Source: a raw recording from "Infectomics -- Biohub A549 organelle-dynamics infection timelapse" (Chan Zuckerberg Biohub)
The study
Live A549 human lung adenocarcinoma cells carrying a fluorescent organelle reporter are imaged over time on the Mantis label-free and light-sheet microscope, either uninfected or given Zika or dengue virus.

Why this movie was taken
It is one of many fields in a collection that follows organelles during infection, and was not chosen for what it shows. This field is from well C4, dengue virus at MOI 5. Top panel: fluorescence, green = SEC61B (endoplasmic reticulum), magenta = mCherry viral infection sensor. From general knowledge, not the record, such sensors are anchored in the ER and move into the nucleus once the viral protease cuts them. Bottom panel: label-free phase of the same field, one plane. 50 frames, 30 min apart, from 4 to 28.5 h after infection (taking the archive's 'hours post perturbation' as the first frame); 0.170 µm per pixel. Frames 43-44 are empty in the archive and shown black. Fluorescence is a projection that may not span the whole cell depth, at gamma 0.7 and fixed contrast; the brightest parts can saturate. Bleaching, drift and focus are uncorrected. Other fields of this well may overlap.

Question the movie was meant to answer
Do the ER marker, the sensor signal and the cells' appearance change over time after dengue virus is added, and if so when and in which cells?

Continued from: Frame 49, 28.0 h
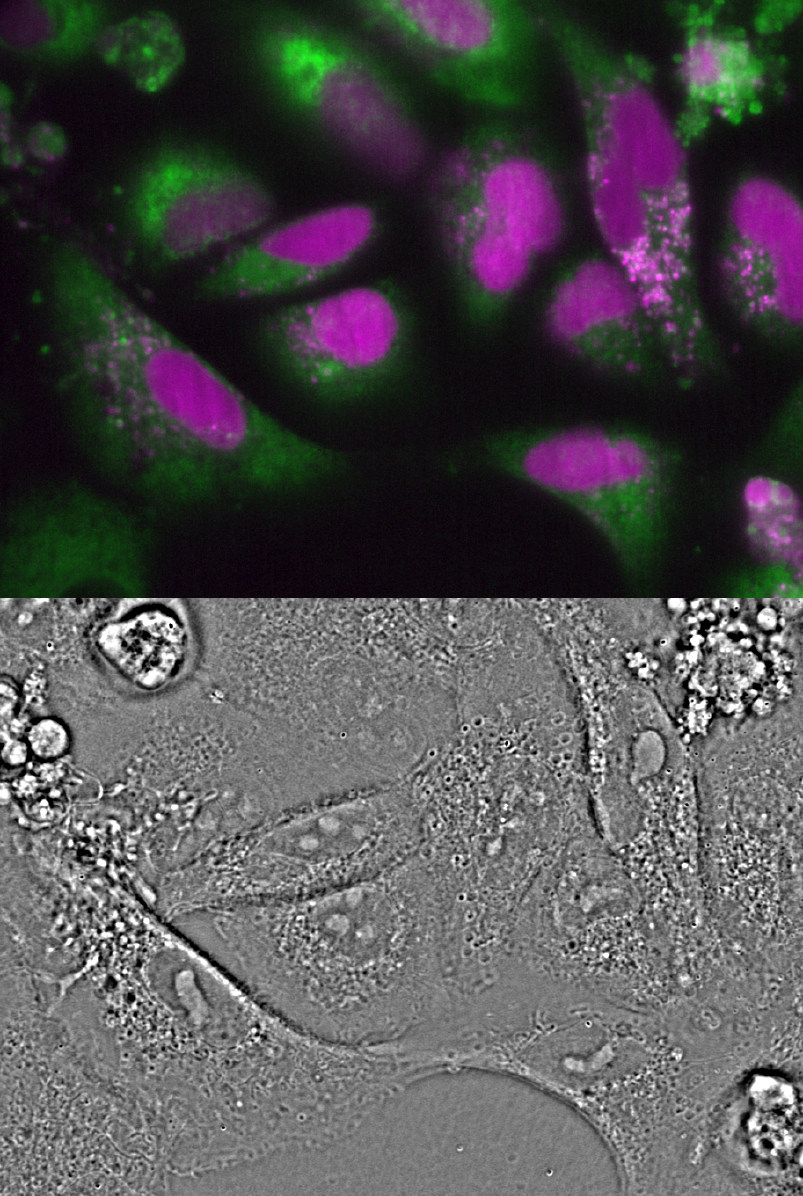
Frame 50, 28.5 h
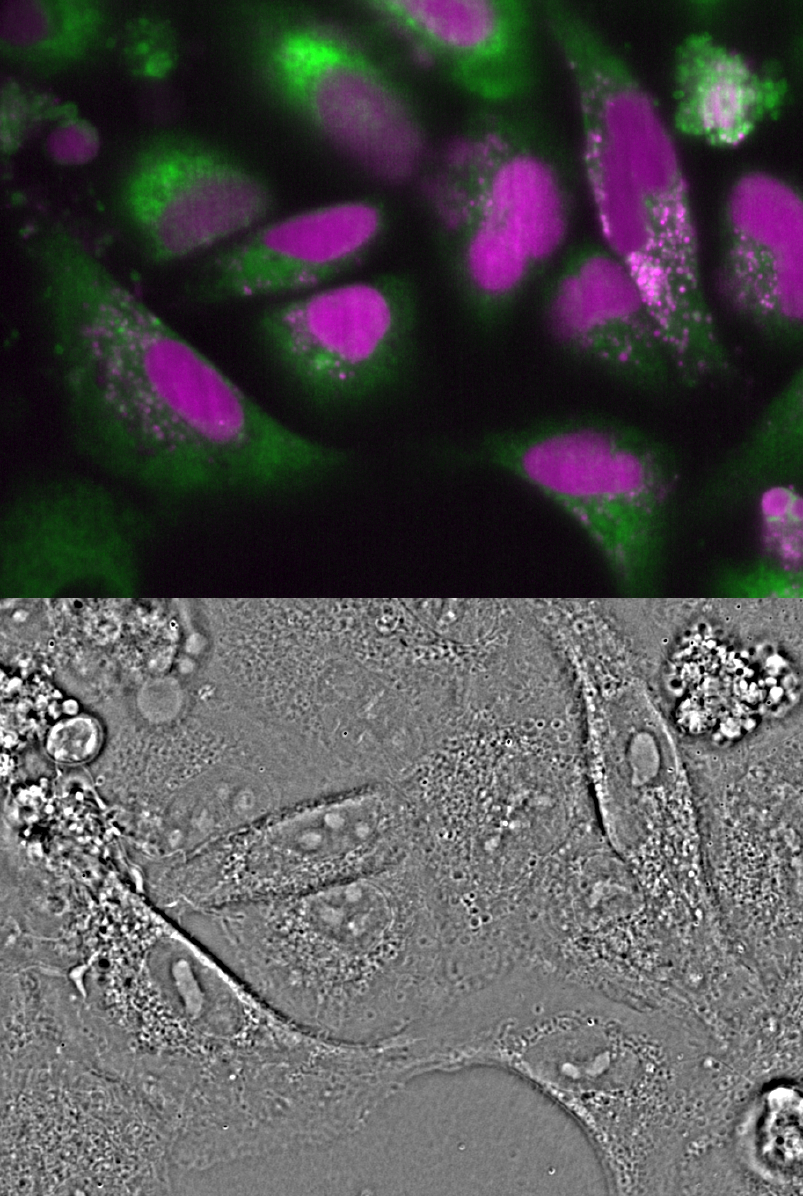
The dead cells move through different stages of breakdown while the survivors barely change. The upper-right corner cell draws its scattered blebs into one compact cluster, with SEC61B-rich fragments around an mCherry-containing core. The swollen corpse at the upper margin loses its smooth, refractile outline and becomes a loose granular mass with less SEC61B, so its membrane has probably ruptured, in secondary necrosis. Among the left-edge cell's remains, a small round mCherry-filled body appears, probably its condensed nucleus moving back into view, so complete leakage now looks less likely.

The puncta-rich cell stays narrow, with its nucleus and nucleolus intact. The other tracked survivors also keep filled nuclei, and the upper central daughters remain the dimmest.

By the end, this field shows uneven, rising nuclear mCherry from about 5 h, and death from about 22 h. Uninfected cells with the same sensor keep darker nuclei than cytoplasm over the same hours and rarely die, so the nuclear signal is very probably dengue protease and the deaths are probably linked to infection. Lasting ER remodelling is not established: only the upper central lineage keeps a dense patch, and its cause is open.

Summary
Dengue makes its proteins at the ER, where the viral protease should release the sensor into the nucleus. At 4 h, nuclei are dark and SEC61B fills a healthy ER. Nuclear mCherry appears faintly from about 5 h, is clear in the small and right-hand cells and faint in the left-edge cell by 8 h, and fills most nuclei by 12–17 h, in line with spreading protease activity. The upper central cell responds last: its nucleus starts to rise at about 13–14 h, more than doubles by 18 h, and stays dimmer than the others in its daughters.

The cells keep ruffling, migrating and dividing. Three divide, at about 10–10.5, 16–17 and 19–19.5 h. Their ER reorganises around the spindle and then recovers, and in the second, released sensor disperses and re-enters the daughter nuclei within half an hour. Fragments of one cell appear at about 22 h. Four more cells then break up, two by 23 h and two at 27–28 h, with blebbing and small mCherry-filled bodies that suggest apoptosis. Most tracked cells, dim and bright, are intact at 28.5 h.

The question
Largely answered for the sensor, partly for the rest. Nuclei are dark at 4 h and most are filled by 12–17 h, first in the small and right-hand cells, latest and weakest in the upper central lineage (compare 4.0, 12.0 and 18.0 h). In three uninfected fields, nuclei stay darker than the cytoplasm throughout, even after division, and a second dengue field of this well fills its nuclei in the same way, so dengue protease is very probably the cause. Appearance changes through death, first in fragments at the upper margin at 22 h, then in sensor-positive cells (23.0 and 28.5 h). Similar deaths occur in dengue-treated cells lacking the sensor but are rare in the uninfected fields, so infection is a probable cause and sensor overload is not required; without a death marker this is not proven. SEC61B shows reversible mitotic changes and perinuclear patches, but no lasting remodelling that follows the sensor. Dense patches here were about as common as in uninfected cells before deaths began, and focus shifts could hide subtle changes.

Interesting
1. Strong responders divided and gave bright daughters, so infected cells may pass infection on through mitosis. The inheritance of nuclear mCherry is well supported in the second division; inheritance of virus is a guess. Track lineages, then stain NS3 and double-stranded RNA in sisters.

2. Two early responders had opposite fates: the small cell died by 23 h, while the right-hand cell divided and both daughters survived. Protease onset may not set death time. Confidence is low with so few cells. Follow many cells with a caspase reporter, alongside uninfected and protease-inhibited controls.

3. The late-responding upper central cell had as much sensor in its cytoplasm as its neighbours, yet its nucleus began to fill some eight hours after the earliest ones. It also built a dense SEC61B patch, as did its daughters, and some concentration remains 9 h after division. Late infection could explain the delay; the patch could be ER around the centrosome, SEC61B overexpression, or slow viral remodelling. The delay and patches are clear, their cause is not. Compare uninfected siblings at matched SEC61B levels, stained for a centrosome marker, double-stranded RNA and NS3, with electron microscopy of the same cells.

